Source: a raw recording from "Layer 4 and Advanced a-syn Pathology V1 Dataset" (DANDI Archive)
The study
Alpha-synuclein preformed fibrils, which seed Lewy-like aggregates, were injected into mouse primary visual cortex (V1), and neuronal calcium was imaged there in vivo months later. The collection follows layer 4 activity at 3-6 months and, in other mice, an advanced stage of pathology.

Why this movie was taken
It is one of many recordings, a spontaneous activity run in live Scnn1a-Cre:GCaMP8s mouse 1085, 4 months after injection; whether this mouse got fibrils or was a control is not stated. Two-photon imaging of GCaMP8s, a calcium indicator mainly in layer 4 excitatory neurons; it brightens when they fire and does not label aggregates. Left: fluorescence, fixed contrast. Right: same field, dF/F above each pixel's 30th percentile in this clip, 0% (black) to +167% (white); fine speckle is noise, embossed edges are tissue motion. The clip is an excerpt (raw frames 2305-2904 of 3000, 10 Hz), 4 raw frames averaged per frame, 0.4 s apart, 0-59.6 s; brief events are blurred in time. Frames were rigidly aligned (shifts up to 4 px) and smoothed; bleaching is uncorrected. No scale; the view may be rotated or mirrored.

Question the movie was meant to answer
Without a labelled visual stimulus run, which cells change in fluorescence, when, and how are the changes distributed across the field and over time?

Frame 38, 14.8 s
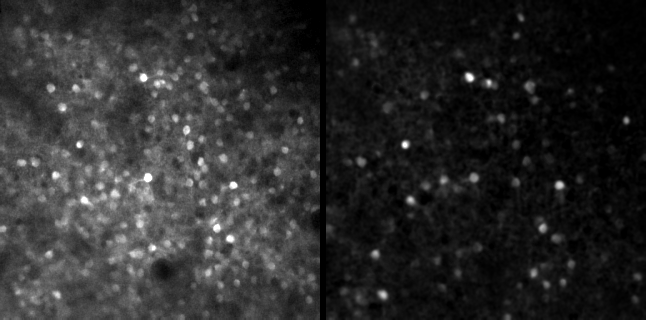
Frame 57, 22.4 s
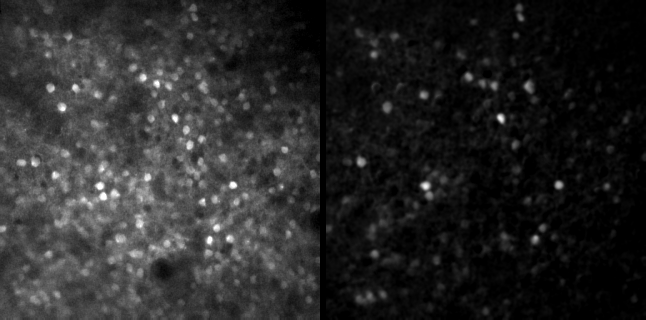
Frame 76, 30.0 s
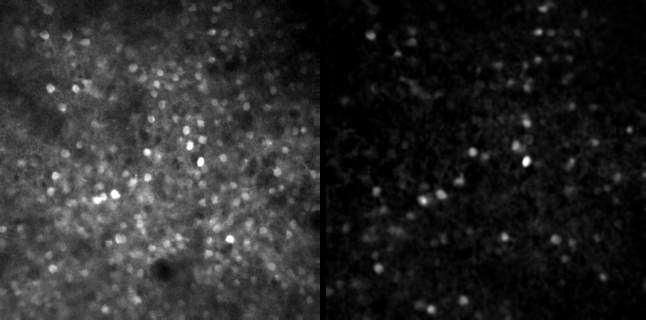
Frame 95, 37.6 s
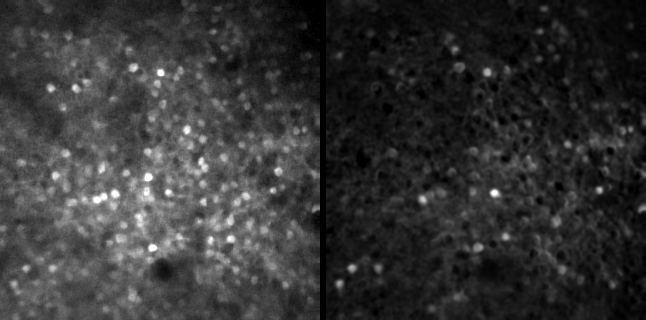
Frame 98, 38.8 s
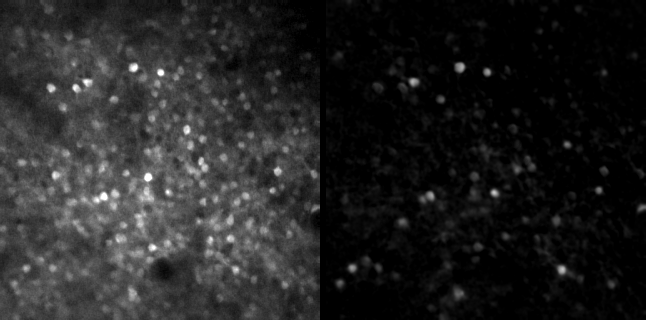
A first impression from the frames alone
Nearly complete replacement of the active layer 4 set within about 2 s, starting at a brain movement. Seen: somata that carried activity to 26.0 s fade together from 26.4 to 28.0 s, and a largely different scattered set is up by 28.8 s. Of about 15 sites active before, one was active after. Inference: an abrupt change of ensemble, possibly set by arousal or locomotion, is more interesting than gradual exchange. The smear at 26.4 s and a raw field that smears again at 35.6 s, just before the next turnover, make a lasting focal step the main rival. Most resting somata keep their contrast, which argues against a large step.

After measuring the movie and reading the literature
Active brain cells swap after a brain movement
In one mouse's visual cortex, cells glowing for seconds faded as the brain shifted and within about five seconds mostly different cells glowed, but these recordings cannot say how much is a change of nerve activity and how much a small change of focus.

The test that would decide this finding, the depth of the imaged plane, cannot be run on these files, and running, pupil and gaze were not recorded. What follows is what the pixels show.

The exchange is there. Of 327 sites, 18 were bright at 22-26 s and 25 at 29-33 s, with none in common. The supplied dF/F panel gives 20 and 27 blobs with one shared, against 12 of 26 in a within-block control. At a lower threshold 9 are shared where chance predicts 7, so the second set is unrelated to the first, not its opposite. Independent slow cells rarely give so low a similarity (p=0.003).

It is slower than stated. The old set fades over 25.2-28.0 s, there is a trough, and the new set builds over about 28-32 s. A lateral jump of 3-4 px falls between 26.4 and 26.8 s and is held near 3 px until about 34 s. The fading begins slightly before it.

Neural change or focus? For a neural change, gains and losses are staggered although the jump takes one frame, and 10 of 12 old cells stay recognisable after fading. In the same mouse's other spontaneous run, sets B and C share no cells at the same lateral position, and B returns. Against it, only 10 of 20 new cells were recognisable beforehand, and 9 of 21 in the sister run, where their silent contrast fell below that in other blocks. Dark structure correlates 0.89 across the switch against 0.97-0.99 within blocks. Quiet structure moves before the new set rises, and change right after the jump is broad across all sites. I put a mainly neural exchange at 0.55 and a mainly focal one at 0.4. Frame averaging could not swap the sites; imaging one plane with lateral-only alignment could.

Clear switches occur in 2 of 6 movies, both from one mouse. Three others give p=0.07-0.33 and one a nominal, uncorrected p=0.02. The mouse's injection is not stated, so nothing follows about pathology.

The record reports none of this. The nearest paper opened, PMC8376248, describes spontaneous V1 layer 2/3 ensembles and cells with positive or negative locomotion correlation; axial motion in awake mice is also known. What would be new is the seconds-long exchange of sustained layer 4 sets, if depth is ruled out. The full 3000 frames with a reference volume would settle that.

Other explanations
1. Lasting axial change accounting for most of the exchange: about 0.4. For: points a-f above, and sharpness dips at switches in both of this mouse's spontaneous runs. Against: stagger and lag, old bodies retained (10 of 12), no tilt or rotation (local lateral residuals within 0.2 px). Lateral return without depth return, or slow axial creep, would answer the lag and the sister run; neither is excluded.
2. Gaze shift onto other parts of a fixed scene, as a cause within the neural reading: untestable, perhaps 0.1-0.15 overall. For: layer 4, sustained recurring sets. Against: seconds-long build-up; whether anything was visible is unknown.
3. Independent slow cells turning over by chance: under 0.02 (p=0.003).
4. Display, bleaching, repeated frames, lateral misregistration: about 0.03. Mean brightness dips at about 28 s but dips of that size occur throughout; old and new sites do not overlap.
5. Fibril pathology: not testable; injection not stated.
PROCESSING: averaging 4 raw frames blurs timing to 0.4 s and hides fast events; the within-clip 30th-percentile baseline sets amplitudes; the 60 s excerpt gives few switches. Averaging or baseline would not replace the set of sites, but single-plane sampling with lateral-only alignment could produce such an exchange if the tissue moved in depth.

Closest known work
Nearest, PMC8376248 (passages opened): awake mouse V1 layer 2/3, spontaneous ensembles under a static blue screen; single cells correlate positively or negatively with locomotion. Same: spontaneous V1 ensembles. Differs: layer 2/3, stability over days; no movement-coupled exchange in the passages read. Left as possibly new: a chance-level, seconds-long exchange of sustained layer 4 sets next to a movement, if it is neural.
PMC5030095 (passages opened): locomotion effects in V1 layers 2/3 and 4; excitatory cells largely non-responsive in darkness. Same: layer 4 and state. Differs: response indices, not set replacement.
PMC7318612 (passages opened): axial shifts of several microns in awake mice; says somata change relatively little. Same: motion confound in V1. Differs: boutons, inert vessel label.
PMC10506534 (passages opened): saccade responses; low rates in V1 layer 4 excitatory cells. Differs: not seconds-long replacement.
PMC8643497 (passages opened): fibril-seeded mice, somatosensory layer 2/3, raised spontaneous activity and synchrony. Differs: area, layer, seeding site, not turnover.
PMC11247929 (passages opened): spontaneous V1 activity by running state, LAMP5 interneurons.
PMC9534749, PMC11281783, PMC5289925, PMC11888233: not opened, abstracts only.

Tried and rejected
My earlier claim that resting bodies of both sets were retained was narrowed: with a different-cell null (95th percentile r=0.87) it holds for 10 of 12 old but only 10 of 20 new cells. 'Equally complete' exchanges in the sister run were narrowed to B/C and C/B2 (0 shared each); A1 shares cells above chance with C1 (5, chance 1.9) and B2 (9, chance 3.0). The claim that the new set stays low at 39.2-39.6 s although displaced carries little weight, because vertical displacement differs then (3-4 px). Quiet bright sites as a focus test are partly circular (chosen for small change). Supplied frames are already aligned, so applied shifts came from edge lines (integer px, approximate). The focal test has no positive control. Spatial clustering of the sets is not significant (p=0.05 and 0.89). Sharpness tracks similarity in this mouse's two runs (r=0.52, 0.65), -0.37 to 0.41 elsewhere.

